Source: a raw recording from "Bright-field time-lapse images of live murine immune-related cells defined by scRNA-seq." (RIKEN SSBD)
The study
The depositors filmed single live mouse cells, then isolated each with an automated cell picker and profiled it by single-cell RNA sequencing, which assigned its type. One set covers three cell lines (T cell, leukemia, hematopoietic progenitor); another covers primary blood CD4+ T, CD8+ T and B cells.

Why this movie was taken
It is one of many recordings in a collection pairing each cell's label-free images with its sequenced type. This cell was typed as the leukemia line; the three lines were apparently imaged as a mixture (inferred from the file name). No treatment or control is recorded; medium, temperature and substrate are unknown. Greyscale transmitted light, Nikon Ti2-E, 20x objective, one focal plane; brightness is optical contrast and depends on focus, not a reporter. 30 frames, 1 min apart, 0 to 29 min. The field is a 32 x 32 µm crop, enlarged 4x (0.08 µm per pixel as shown; original 0.32 µm), with fixed contrast and no frames dropped or averaged. The crop appears re-centred on the cell in each frame, so travel across the dish cannot be read. It was not chosen for any event and may be uneventful.

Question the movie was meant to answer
What do the outline, size and internal texture of a single live cell of this type look like over about half an hour, and do they change?

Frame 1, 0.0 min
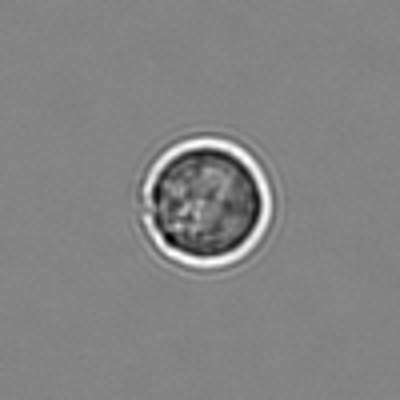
The subject is a single mouse leukemia-line cell, a blood-lineage cell that divides without normal restraint. Cells of this kind usually have a large nucleus in a thin layer of cytoplasm containing mitochondria, vesicles and endosomes. A contractile actin-myosin cortex under the membrane pulls the cell round unless adhesion or local actin growth deforms it, while ion pumps hold its volume steady. The recording asks how stable outline, size and internal texture are over half an hour, before sequencing identifies the cell.

At the start the cell is rounded and apparently intact. Its nearly circular outline, roughly 9 to 10 µm across, fits a cortex under even tension and little or no spreading, and its sharp, strongly refracting edge argues against a lysed cell. The interior is mottled, with the coarsest granules clustered toward one side, probably organelles crowded beside an off-centre nucleus, though no nuclear boundary can be made out in this unlabelled image. On that same side the bright rim is interrupted at one narrow spot. A small bleb, a fine protrusion or a local membrane indentation could each cause this, as could something stuck to the surface. Nothing shows condensed chromosomes or a division furrow, so interphase is likely but unproven.

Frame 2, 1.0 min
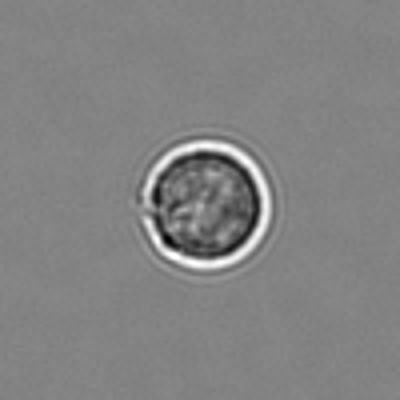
The cell's contents shift slightly while its surface nearly holds still. Within a minute the interior turns as a whole by about 5°, whereas the gap and the two dark patches along the nearby edge move by 2° or less, so the cytoplasm is probably slipping a little beneath the cortex, or the cell is tilting slightly. Most of the mottled pattern survives this turn. The clearest rearrangement is on the organelle-rich side, where separate bright granules give way to a few short streaks running inward from the interrupted part of the rim. Vesicles and mitochondria there are probably being jostled by motor activity and diffusion, as in other live cells, although a small focus change could also alter such fine texture.

The outline remains round with no clear change in diameter, as expected if cortical tension and volume control are steady. The gap persists, with a faint dark spot just outside it now slightly clearer. That mildly favours a lasting surface feature, such as a fine protrusion, fold or attached particle, over a bleb, since a bleb is typically retracted over 1 to 2 min in other cells (PMC4632591).

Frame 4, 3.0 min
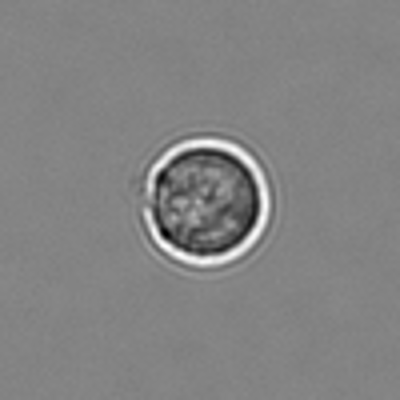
The cell turns slowly in place while its surface remodels locally. Over two minutes the interior, the far edge, the rim gap and the more distant dark patch all turn in the same direction by about 5 to 8°, as expected if a loosely held cell rocks as a unit. The dark patch nearest the gap goes farther, about 1.2 µm along the edge and away from the gap, so roughly half of its movement is its own. In that sector the edge loses its smooth curve and becomes flatter, with a slight corner at its far end. The membrane and cortex there are probably being reshaped on top of the rocking, by uneven actin-myosin tension or a shallow infolding, although a slight tilt could contribute.

The rest of the outline stays round, with no clear change in diameter, so volume control appears intact. Granules on the gap side also change relative to one another, supporting continued organelle movement. The gap has now lasted three minutes, further weakening a brief bleb as its cause.

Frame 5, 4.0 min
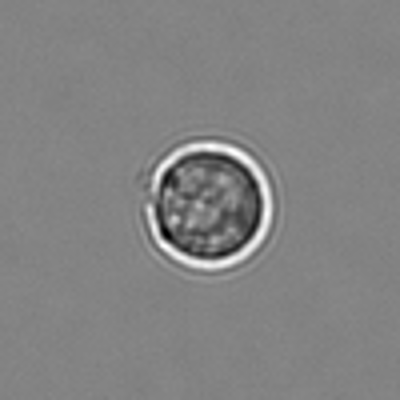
The cell keeps turning in the same direction, and keeps adjusting one sector of its surface, without changing size. Over this minute the interior, the far edge and the rim gap turn together by about 6 to 7°, which again fits a loosely held cell rocking in place. Within the irregular sector, the corner on one side of the gap softens into a rounder curve, and the dark patch beneath it becomes more diffuse, spreading slightly inward. On the other side, the edge now runs straighter from the gap to the second dark patch and bends more sharply there. The reshaping is shifting around the gap rather than steadily deepening at one spot, which probably reflects small, changing differences in cortical tension or membrane attachment. It gives no sign of a growing protrusion or of spreading.

The gap and the faint dark material just outside it persist, still consistent with a fold, fine protrusion or attached particle. Beyond the turn, one granule near the second patch stands out more brightly and darker areas form on the side away from the gap. Organelle movement probably contributes, though focus could too. The unchanged diameter and sharp rim still indicate an intact cell holding its volume.

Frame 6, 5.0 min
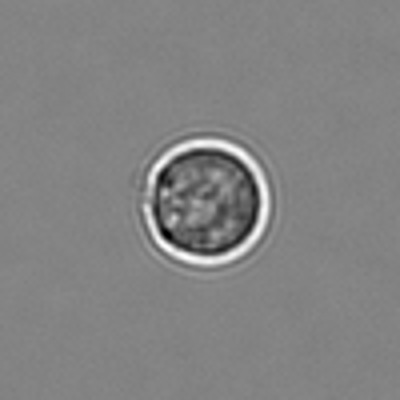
The cell swings back, turning by about 5° in the opposite direction, while its surface feature becomes less pronounced. The interior moves as a unit with its pattern largely preserved, and the gap, both dark patches and the far edge shift the same way by about 2 to 7°. A reversal this soon fits rocking about a loose attachment better than a steady roll or a directed swirl of the cortex.

The rim gap has partly filled with a dim band, and the dark material just outside it has faded. The two rim ends still do not quite line up, leaving a small step. A shallow fold relaxing, or a fine protrusion shortening or tilting out of the focal plane, would fit; one frame cannot separate these from a slight focus change. The flattened edges on either side persist, so the cortex in this sector has not rounded up.

Relative to one another, most granules and dark areas keep their arrangement. One just inside the gap brightens, another near the second patch looks elongated and a central one dims, so organelle transport appears modest over this minute. Diameter and rim sharpness are unchanged, consistent with an intact cell holding its volume.

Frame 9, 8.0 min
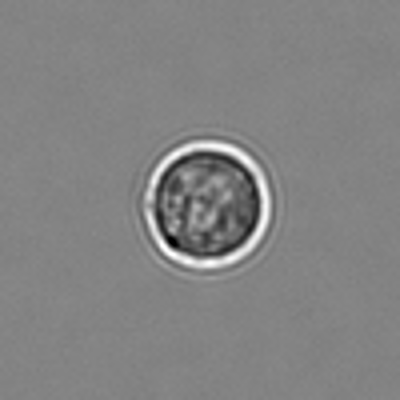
The cell rounds up part of its irregular sector while another part stays deformed, and its interior changes more than at any earlier time. On one side of the rim gap, the dark patch stretches along the edge by 6 min and is largely gone from it by 7 min, leaving a diffuse dark area just inside, as the flattened edge becomes a smooth curve. Local cortical tension is probably evening out or a shallow fold relaxing. The patch on the other side stays dark and compact beside its bent edge, so a uniform focus change is a poor explanation.

The cell also turns by about 5° between 6 and 7 min, in the same direction as its swing back at 5 min. After that turn is allowed for, much less of the internal pattern carries over from minute to minute than before. Granules may be regrouping faster, but the cell may equally be tipping out of the focal plane, which would bring different organelles into view.

The gap reopens clearly at 6 and 7 min, so its fading at 5 min was a fluctuation. By 8 min the step is nearly gone and only a dim spot remains; this closure could also prove temporary. The unchanged diameter indicates steady volume.

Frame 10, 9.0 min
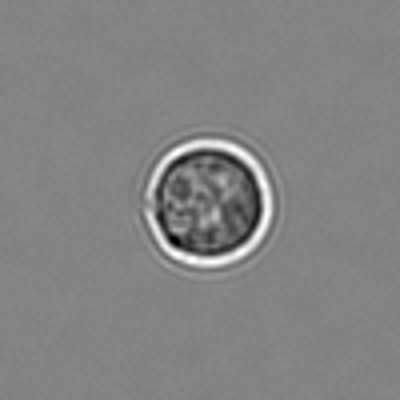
The cell's surface feature strengthens again at the same site, so the weakening at 8 min was temporary. The rim dims more deeply and over a longer stretch at the gap, with the edge running straighter from the gap to the remaining dark patch, which stays compact beside its bend. A feature that fades and returns in one place probably marks a persistent fold, fine protrusion or attached particle that flexes or tilts through focus, rather than a series of independent blebs. The sector on the other side of the gap keeps its smooth curve, so its rounding has held.

Inside, the pattern changes strongly again. The dark spot near that smoothed sector broadens back into a rounded area about 1.5 µm across, as it was at 7 min, while the bright granules around the centre regroup into a stronger elongated patch. Organelles crowding together or moving vertically could produce this, as could a slight tip of the whole cell; a new vacuole cannot be inferred. Diameter remains steady, consistent with maintained volume.

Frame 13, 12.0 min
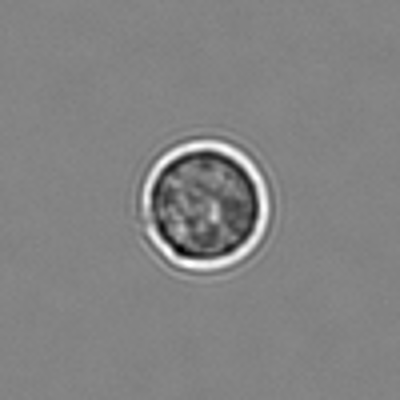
The cell continues to turn back as a unit, by roughly 10 to 13° over three minutes, mostly between 9 and 11 min. The rim gap and the compact dark patch each shift about 1 µm along the edge in the same direction, and the central bright granule, the dark interior areas and the far edge turn the same way. This undoes the turn of the first four minutes and leaves the cell close to its starting orientation. Such shared, reversing motion points to passive rocking of a loosely held cell more than to local membrane flow or a cortex swirling steadily with its cytoplasm.

The cortex also deforms: the edge between gap and patch is straighter by 11 min and stays so, perhaps from locally higher tension or a shallow fold. Because the gap travels with the cell, it is probably attached to its surface.

The rounded dark area seen at 9 min persists at 10 min, then breaks up and fades, so it was more likely a transient organelle arrangement or focus effect than a stable vacuole. Diameter remains steady.

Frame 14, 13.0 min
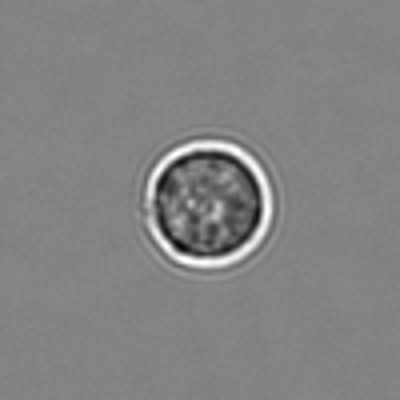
The cell rocks the other way again, while the cortex relaxes in its most deformed region. In one minute the interior and the far edge turn by about 7 to 8°, the rim gap by a similar amount (about 0.6 µm along the edge), and the dark patch by about 5°. Nearly rigid turning in place therefore accounts for most of this movement, with only a small local difference at the patch.

The bend beside the patch softens, and the patch spreads along the edge instead of sitting in a sharp corner. Locally raised tension is probably evening out, or a shallow fold opening, though a slight tilt would look similar. The gap is still present, with a small speck just outside it, again consistent with a fine protrusion or attached particle.

Inside, a bright granule appears between the gap and the central granule, and the dark area on the patch side breaks into smaller spots. Organelle movement, including in depth, is likely. Diameter stays steady.

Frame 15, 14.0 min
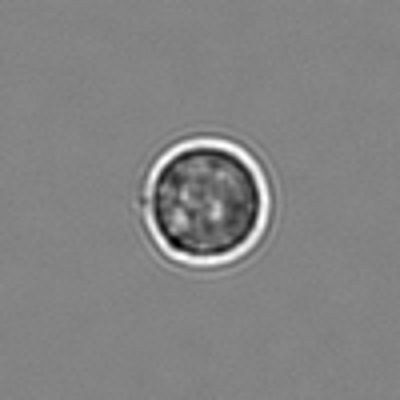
The cell's surface feature now looks more like something outside the membrane than a fold in it. The rim beside it stays dim but loses its step, while the speck just outside becomes a compact dark dot, favouring a fine protrusion or attached particle. Tilt or focus could contribute to its clarity.

The dim site moves about 0.8 µm further along the edge, away from the dark patch, which shifts only about half as far in the same direction, and the interior turns by about 3°. Continued rocking combined with some uneven surface movement would fit.

The relaxation at 13 min was temporary: the patch darkens and compacts again and the bend beside it sharpens, probably as local cortical tension rises or a shallow fold re-forms. Between patch and speck, scattered granules merge into a larger bright cluster, consistent with organelles crowding together or shifting in depth. Diameter stays steady.

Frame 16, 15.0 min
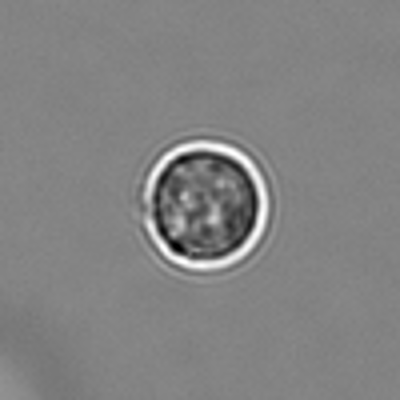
The cell's surface feature becomes more diffuse: the dark dot outside it turns faint, while the dim stretch of rim lengthens slightly and regains a small step. The dot's clarity at 14 min was therefore temporary, which weakens the case for something wholly outside the membrane. A fine protrusion or attached particle tilting through focus still fits, as does a fold that flexes.

The neighbouring dark patch enlarges along its flattened edge, and the bend beside it sharpens into a small notch, probably from higher local cortical tension or a deepening fold. The cell as a whole turns little, by about 2°, while gap and patch shift slightly the other way, so the rocking has nearly paused. Inside, the bright cluster near the patch breaks up and dims without moving far, consistent with organelles dispersing slightly or changing depth.

Diameter stays steady. A broad, blurred object, perhaps another cell, enters the field's edge roughly 10 µm or more away, without contact; because the crop follows this cell, either could have moved.

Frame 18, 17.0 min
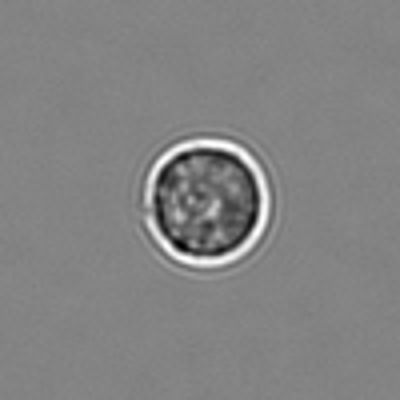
The cell's cortex relaxes where it was most sharply bent, while a slight flattening appears elsewhere. The notch beside the dark patch persists at 16 min, then softens by 17 min as the patch shrinks, probably because local tension eases or a shallow fold opens. Meanwhile the edge roughly opposite the patch becomes straighter, with faint corners. This suggests that small tension differences are no longer confined to the gap sector, though one frame cannot establish a lasting change.

The rim gap stays in place and narrows to a sharper step, while the faint dark material outside it largely disappears. That leaves a fold at least as plausible as a protrusion or particle.

Inside, the bright granule near the gap gives way to smaller spots around a dark centre, whereas the elongated central granule persists. Organelles are probably separating or changing depth. Diameter remains steady. The blurred neighbouring object is gone by 16 min, without contact, so no influence on this cell is evident.

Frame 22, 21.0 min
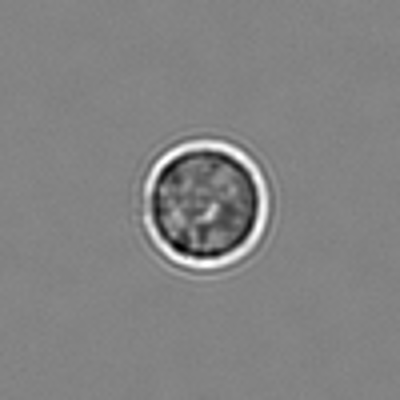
The cell rocks once more, back by about 6° at 18 min and forward again by about 8° between 19 and 21 min, while its most irregular surface feature flattens. The interior, the far edge and the dark patch take part in both swings, so the cell still turns nearly as a unit about some loose hold. The rim gap stays narrow through 19 min with a faint speck outside it. From 20 min the step fills in and the gap spreads into a shallower dim band about 2 µm long. A fold flattening or a fine protrusion tilting out of focus both fit. The flattening opposite the dark patch at 17 min rounds out within a minute or two, so it was brief and slight.

The patch stays in its sector, growing inward at 20 min before spreading along the edge, which probably reflects continued small changes in cortical tension or membrane folding.

Inside, the elongated central granule keeps its place within the cell and becomes more distinct, with a short tail by 21 min, while the smaller spots around the dark centre near the gap fade. The persistent granule could be a large organelle or tight cluster, with smaller ones moving around it or in depth. Steady diameter still indicates maintained volume.

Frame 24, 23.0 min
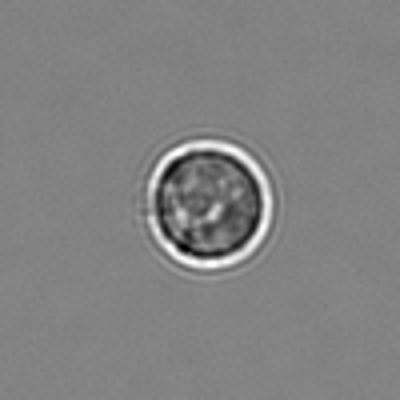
The cell's surface feature stays at the same site and becomes more distinct, with hardly any turning of the cell over these two minutes. The dim band of rim, about 2 µm long, persists throughout, and a faint speck reappears outside it at 22 min. By 23 min a dark streak crosses the band, reaching a little under 1 µm beyond the rim and slightly inside it. That shifts the balance back toward a fine protrusion or attached particle tilting through focus, although a fold disturbing the optical fringe around the cell could look similar.

The dark patch keeps its place, with a darker spot just inside it. On the other side of the gap, the edge straightens slightly, perhaps from a small difference in cortical tension, but one frame cannot show that it will last.

Inside, the central granule persists while its short tail fades, and granules near the gap gather into a brighter, more compact spot, consistent with local organelle crowding or movement in depth. Most of the internal pattern is now carried over from minute to minute. Diameter remains steady, again fitting maintained volume.

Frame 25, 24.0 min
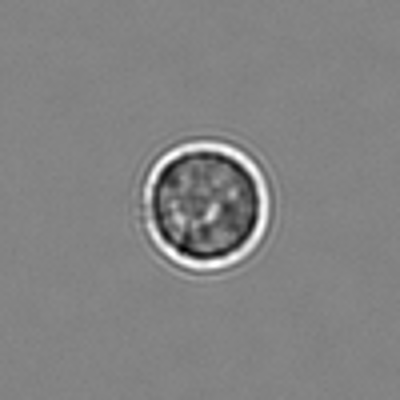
The cell rocks back by about 4° over this minute while its edge evens out. The interior and the far edge turn together by the same amount with the pattern well preserved, so this is again a nearly rigid turn in place. The stretch that had straightened on the far side of the rim gap curves again and loses its heavy dark border, so that flattening was brief. The dark patch on the other side also shrinks, though a slight bend remains there. Both changes fit small differences in cortical tension easing, although a slight focus shift could also thin the dark border.

The surface feature stays on the same part of the cell but weakens. The dark streak no longer clearly crosses the rim, leaving a dim, shallow band with faint dark material just outside. A fine protrusion or particle tilting through focus still fits, and so does a shallow fold, so the streak at 23 min does not settle which it is.

Inside, the elongated central granule and the larger dark areas keep their arrangement relative to one another. The compact bright spot near the gap spreads and dims, probably as its organelles separate or change depth. Diameter remains steady.

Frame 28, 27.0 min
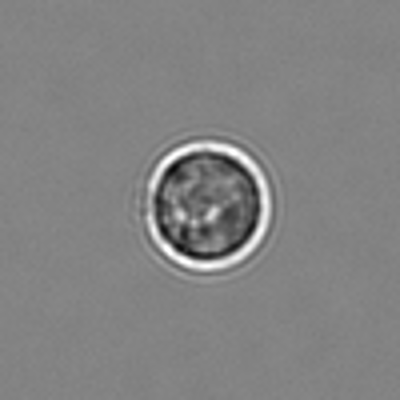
The cell keeps its size but rocks forward again, by roughly 10° between 25 and 27 min, while its last clearly bent stretch of edge evens out. The interior and the far edge turn together with their pattern nearly intact, so the cell is moving as one body rather than rearranging.

The dark patch stays against the bend through 26 min. By 27 min the edge there is smoother, and the strongest dark spot lies about 1 µm further in, separated from the rim. A shallow fold opening as cortical tension evens out would fit, with the inner spot being nearby cytoplasm or organelles; a slight tilt is also possible, and earlier relaxations here reversed.

The rim gap remains a shallow dim band about 2 µm long, with faint dark material just outside it. This mildly favours a fine protrusion or attached particle over a fold alone.

Inside, the elongated central granule holds its place within the cell. The granules near the gap regroup into a compact bright spot by 26 min, while the one on the far side of the central granule fades by 25 min and does not return as a distinct spot. Small organelles are probably shifting locally or in depth around a more stable structure.

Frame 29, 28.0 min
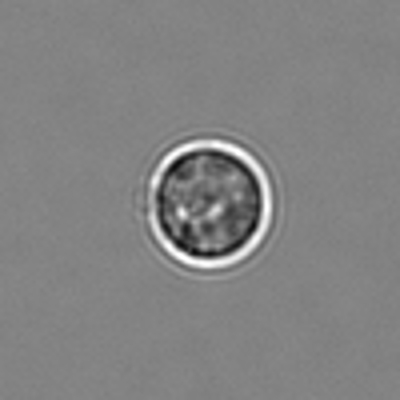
The cell's surface partly undoes its recent smoothing without changing overall size. The dim band of rim at the surface feature lengthens slightly, to a little over 2 µm, and faint dark material remains just outside. This fits the same persistent protrusion, attached particle or fold tilting or flexing.

On the neighbouring stretch, the edge runs a little straighter and the inner dark spot links back to the dark border. Local cortical tension may be rising slightly again, though the change is close to the usual minute-to-minute variation.

Inside, the central granule and the compact bright spot near the gap both hold their places, and the cell turns by only about 1°, so the rocking has paused. The small spot between them fades, while a faint one on the far side of the central granule becomes more distinct, probably as small organelles shift in depth. Steady diameter and a sharp rim still fit an intact cell holding its volume.

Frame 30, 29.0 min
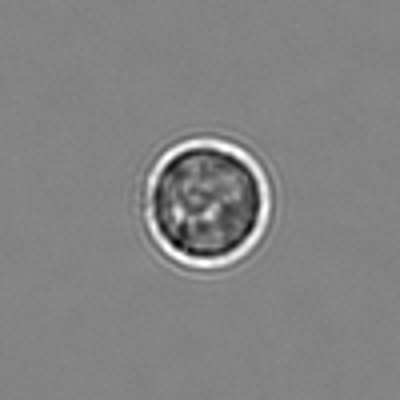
The cell ends the recording still round, intact and holding its volume, with only small adjustments at its surface and inside. The dimmed rim and faint dark material outside it persist on the same part of the cell, so the surface feature has lasted throughout, whether it is a fine protrusion, an attached particle or a fold. Roughly opposite the dark patch, the edge gains a shallow flattening with a slight kink, probably a small difference in cortical tension. Similar irregularities were brief, and this one has no later frame to test it.

The central granule, the bright spot near the gap and the dark patch keep their relative places, and the cell turns by only about 1° in this minute. The fine texture between the two bright spots and the far edge regroups around a darker centre, consistent with small organelles shifting locally or in depth.

Over 29 minutes, diameter varied by only about 1%, the cell rocked back and forth by up to about 20°, and internal texture changed most in the first ten minutes and least in the last ten. No sustained spreading, division or lysis is visible. That describes this one cell and does not by itself identify its type.

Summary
A blood-lineage cell like this one stays round when its actin-myosin cortex pulls evenly and ion transport holds its volume, while motors and diffusion move its organelles. This leukemia-line cell remained round, intact and about 9 µm across from 0 to 29 min, its diameter varying by only about 1%. It was not still: interior and edge rocked together in the image plane, turning about 20° one way by 4 min, back past the start by 12 min, then to and fro by about 10° at a time, ending about 20° from the start. Most steps were under 6° per minute. By a rough estimate, a free sphere of this size in water would turn about 30° in a minute by thermal motion alone, so the cell was probably held loosely at some point. Surface irregularity stayed mainly in one sector that turned with the cell. There a dim gap in the rim persisted throughout, weakest at 8 min, usually narrow until 19 min and then a broader, shallower band about 2 µm long. The nearby dark patch and bent edge sharpened and softened, probably through small changes in cortical tension or a shallow fold. Internal texture changed most at about 6 to 9 min and became steadier after 20 min. The cell showed no sustained spreading, division or lysis.

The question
The movie answers this clearly for outline and size, but only partly for texture. The cell keeps a nearly circular outline and steady diameter, with only brief or local flattening and one lasting surface feature. Its interior is mottled and changes more: scattered granules at 0 and 5 min give way to an elongated central granule, clear from about 10 min, and a bright cluster near the gap, recurring from about 14 min. Much of the apparent movement is the whole cell turning, and one focal plane cannot separate the rest from tilt or focus change, nor identify organelles or the nuclear boundary. This cell cannot stand for its line: three other leukemia-line cells in the collection are elongated, cover roughly twice the area, and change outline every minute, with a broad changing end and a narrow knob that suggest a front and a tail.

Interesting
1. This cell is in a round, apparently resting state that the three other leukemia-line cells do not share. It could be unattached enough to lack traction, between bouts of movement, recently divided or stressed. In human chronic lymphocytic leukemia, round and polarised cells coexist, and the round ones move less (PMC7010256). I am confident of the difference, not of its cause. Longer filming with viability, cell-cycle and actin markers would test it.

2. The cell carries a lasting surface feature: a dim rim gap with faint material outside it. Because it turns with the cell, it is probably attached to it, as a fine protrusion, attached particle or vesicle, or fold. I am confident that it persists, but not of its identity. Membrane and actin dyes with faster three-dimensional imaging would separate these; if it is a tether, releasing it should let the cell spin freely.

3. The cell may have a weak polarity. The gap, dark patch and bright granule cluster stay on one side, turning with it, perhaps beside an off-centre nucleus. Round leukemia cells can hide a molecular polarity (PMC7010256). Confidence is low, because tilt or contact could contribute. Labelling nucleus, centrosome, actin and myosin would test it. The same dyes, with mitochondrial and lysosomal ones, would show whether the long-lived central granule is an organelle, a cluster or part of the nucleus.

